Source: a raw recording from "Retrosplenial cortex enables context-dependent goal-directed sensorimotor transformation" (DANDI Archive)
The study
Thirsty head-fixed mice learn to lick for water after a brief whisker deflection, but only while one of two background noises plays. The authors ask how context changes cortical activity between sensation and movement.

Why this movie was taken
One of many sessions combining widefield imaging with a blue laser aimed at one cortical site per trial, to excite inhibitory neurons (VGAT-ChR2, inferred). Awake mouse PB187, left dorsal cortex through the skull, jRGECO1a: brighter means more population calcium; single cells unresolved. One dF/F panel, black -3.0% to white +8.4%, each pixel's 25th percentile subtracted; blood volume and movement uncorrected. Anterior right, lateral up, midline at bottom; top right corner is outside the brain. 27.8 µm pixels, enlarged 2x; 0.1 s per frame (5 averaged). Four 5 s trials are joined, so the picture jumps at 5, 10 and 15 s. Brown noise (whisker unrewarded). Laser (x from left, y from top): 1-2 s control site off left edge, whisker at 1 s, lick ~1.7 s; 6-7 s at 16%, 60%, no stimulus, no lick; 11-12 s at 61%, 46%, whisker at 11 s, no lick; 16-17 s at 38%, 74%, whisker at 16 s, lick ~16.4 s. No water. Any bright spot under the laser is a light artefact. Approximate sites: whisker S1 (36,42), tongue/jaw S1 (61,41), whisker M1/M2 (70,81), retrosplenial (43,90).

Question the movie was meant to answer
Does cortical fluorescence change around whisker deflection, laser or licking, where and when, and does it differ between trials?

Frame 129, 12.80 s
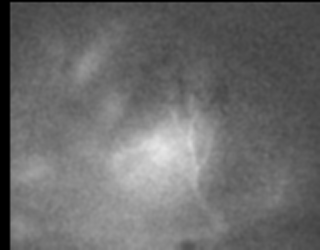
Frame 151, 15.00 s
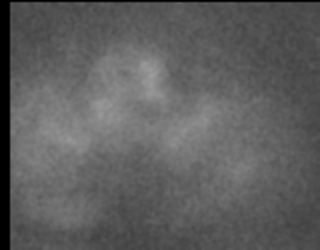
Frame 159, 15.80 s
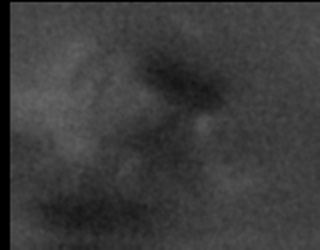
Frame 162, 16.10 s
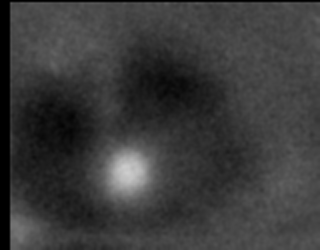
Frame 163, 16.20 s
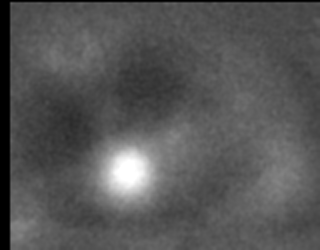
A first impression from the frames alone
Different veins brighten in different trials, each draining the cortex just lit by the laser. Seen: after the tongue/jaw S1 laser, a branching vessel tree running from that site to the midline brightens (12.5-14.7 s). After the trunk/parietal laser, a different, diagonal vessel starting beside that light spot brightens (17.6-19.3 s) and fades by 19.9 s, while the first tree is barely visible. The notes treat all lines as generic blood volume or motion. Bulk motion should not pick one vessel per trial, and the 1-2 s lag is typical of blood flow. Known: blood oxygenation changes how much light vessels absorb, blue light alone can dilate vessels, and some inhibitory neurons release vasodilators. Guess: the lines are draining veins filling with more oxygenated blood, so they mark which territory received extra flow, driven by light, inhibitory neurons or limb activity. Against a laser-only cause: both lines appear weakly at 3.4-4.0 s after the off-brain laser, and no clear vein marks the posterior site after 7 s.

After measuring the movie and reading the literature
Veins near laser-lit cortex brighten afterwards
In 5 of 9 trials in three mice, a surface vein beginning near the spot of cortex lit by a blue laser turned brighter one to three seconds later, probably because better-oxygenated blood reached it, but the same veins can also brighten around licking with no laser on the brain.

Untested first: no blood-oxygen measurement, no opsin-negative jRGECO1a movie and no average over many trials were available. What follows is a pattern in few trials, with an inferred cause.

When cortex receives more blood than it uses, surplus oxygen leaves through its draining veins. This movie appears to show that outflow. After the tongue/jaw laser a branching vessel beside the site brightens by 0.64 points above its flanks, against 0.06 after the trunk/parietal laser; a diagonal vessel beginning about half a millimetre from the second site rises by 0.77 after its own laser. Peaks come about 2.6 s after laser onset. Profiles are symmetric in 5 of 6 vessels, unlike displacement.

The count is modest. Across three jRGECO1a mice a vein near the lit site brightened clearly in 5 of 9 on-brain trials, with two misses and two ambiguous. Without licking it was 4 of 6 on-brain and 0 of 4 off-brain. The cleanest case is PB188, with no stimulus or lick: one site raised one vein (+0.42) and not the other (-0.07), and the second site did the reverse (-0.04, +0.49).

Against a laser-only account: repeating PB188's first site with whisker, lick and water gave no later rise. The diagonal also climbs late in the tongue/jaw trial (+0.55). All 3 off-brain lick trials show vein rises, and with no laser the same veins brighten after licking, at similar latency. The main movie's diagonal case was itself a lick trial. The laser therefore biases the vein rather than dictating it.

Could processing make this? The 25th-percentile subtraction is one constant per pixel and five-frame averaging is local in time, so neither can add a trial-specific vein. Joining trials can carry a fading vein into the next baseline; dividing by dark vessel pixels, or white clipping near bright cortex, can alter sizes. The excerpt of four trials limits generality.

Why brighter? With 563 nm excitation and 645/110 nm collection, deoxygenated blood absorbs more of the emitted light (established knowledge), so oxygen gain should brighten veins. Inhibitory-neuron photostimulation is known to lower deoxyhaemoglobin in draining veins (PMC7174996, opened), the nearest paper. Light alone can dilate arterioles (PMC5290324), above the intensity used here. The tdTomato laser mouse showed no site-linked vein in 2 trials, but its sites were near the edges.

The passages I read of the source paper do not mention vessels; its 300 ms PCA window precedes these rises. What is left as new is the site-dependent vein in awake mice, in uncorrected calcium fluorescence: a caution for late windows near vessels, not a new biology.

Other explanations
1. Behaviour selects the vein (about 25% as main cause; a real contributor in lick trials). For: 3 of 3 off-brain lick trials show vein rises (main 1; other6 2 and 4, diagonal +0.22 and +0.33 late); in the no-laser movie the tree reaches 1.08 and the diagonal 1.2 after a rewarded lick, in that order, and after a later lick mainly the tree (0.43 against 0.08 at 24-25.5 s); main trial 4, the strongest diagonal case, also had whisker and lick. The reader's own 'would refute' condition is partly met. Against: 4 of 6 on-brain but 0 of 4 off-brain trials without a lick; unlisted movement remains possible.
2. Light-only dilation (about 25%, not separately tested). For: blue light dilates arterioles in naive mice above 12.5-25 mW/mm2 (PMC5290324). Against: 8 mW/mm2 here (definitions may differ); in the tdTomato mouse the same vessels change by at most 0.22 in control and on-brain trials alike, but both sites are near the edges.
3. Brain motion (about 4%): 5 of 6 profiles symmetric; frame shift itself could not be measured in dF/F.
4. Light spill or jRGECO1a photoconversion (about 3%): explains the round spot, not a branching line peaking 1.6 s after light-off.
5. Neuronal calcium (under 2%): thin, slow, vessel-shaped and running to the sinus.
6. Processing: see full report; about 2%.

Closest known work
Nearest, PMC7174996 (opened): photostimulating SST or nNOS interneurons raised local blood volume and oxygenation, with deoxyhaemoglobin falling clearly in draining veins; naive animals gave no response. Same: inhibitory neurons, local light, draining veins. Differs: anaesthetised, spectroscopic, a single region. Left as new: several sites in the same awake mice, different veins, seen as brightening in uncorrected red calcium fluorescence. It cites Anenberg 2015, Uhlirova 2016 and Vazquez 2018 for blood-flow rises on VGAT-neuron stimulation, and Uhlirova for awake animals.
Anenberg 2015 (PMC4640302; not in the open collection; title only): GABA-neuron stimulation can lower activity while raising cortical blood flow.
PMC5290324 (opened): blue light alone dilates arterioles, not veins, in naive mice.
PMC12119086 (opened): blood occlusion mimics activity with GFP; no laser, no vein-by-site mapping.
PMC11931294 (opened): locomotion first lowers haemoglobin in large draining veins in awake mice.
PMC11177117 (opened): jRGECO1a with haemoglobin reflectance, the method that would settle it.

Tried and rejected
Main trial 2 (posterior site): two traces gave no brightening (P2 -0.19/-0.22; P2b -0.16/-0.12): miss. PB188 trial 2 (same site as trial 1, with whisker, lick and water): M +0.23 during the laser, -0.04/+0.04 after; TJ -0.20/+0.01: miss. PB189 trial 4: first counted as a fit; on re-check vein B rose as much after the other site's laser, so now ambiguous. Other6 trial 1 (x 72%): trunk +0.66 during the laser, but +0.50 and +0.40 in off-brain lick trials; frontal vein only +0.09/+0.10 (null 0.07), and +0.14 late in lick trial 4: ambiguous. Main trial 3: the 'other' vein reaches nearly the same late value (+0.55 against +0.62). tdTomato: no site-linked vessel, but sites near the edge and strong edge artefacts, so not a clean negative. Frame displacement could not be tracked in dF/F. Vessel traces were drawn after seeing the maps, so only between-trial contrasts count as a test; no formal statistic on site-vein pairing was run, with nine trials.

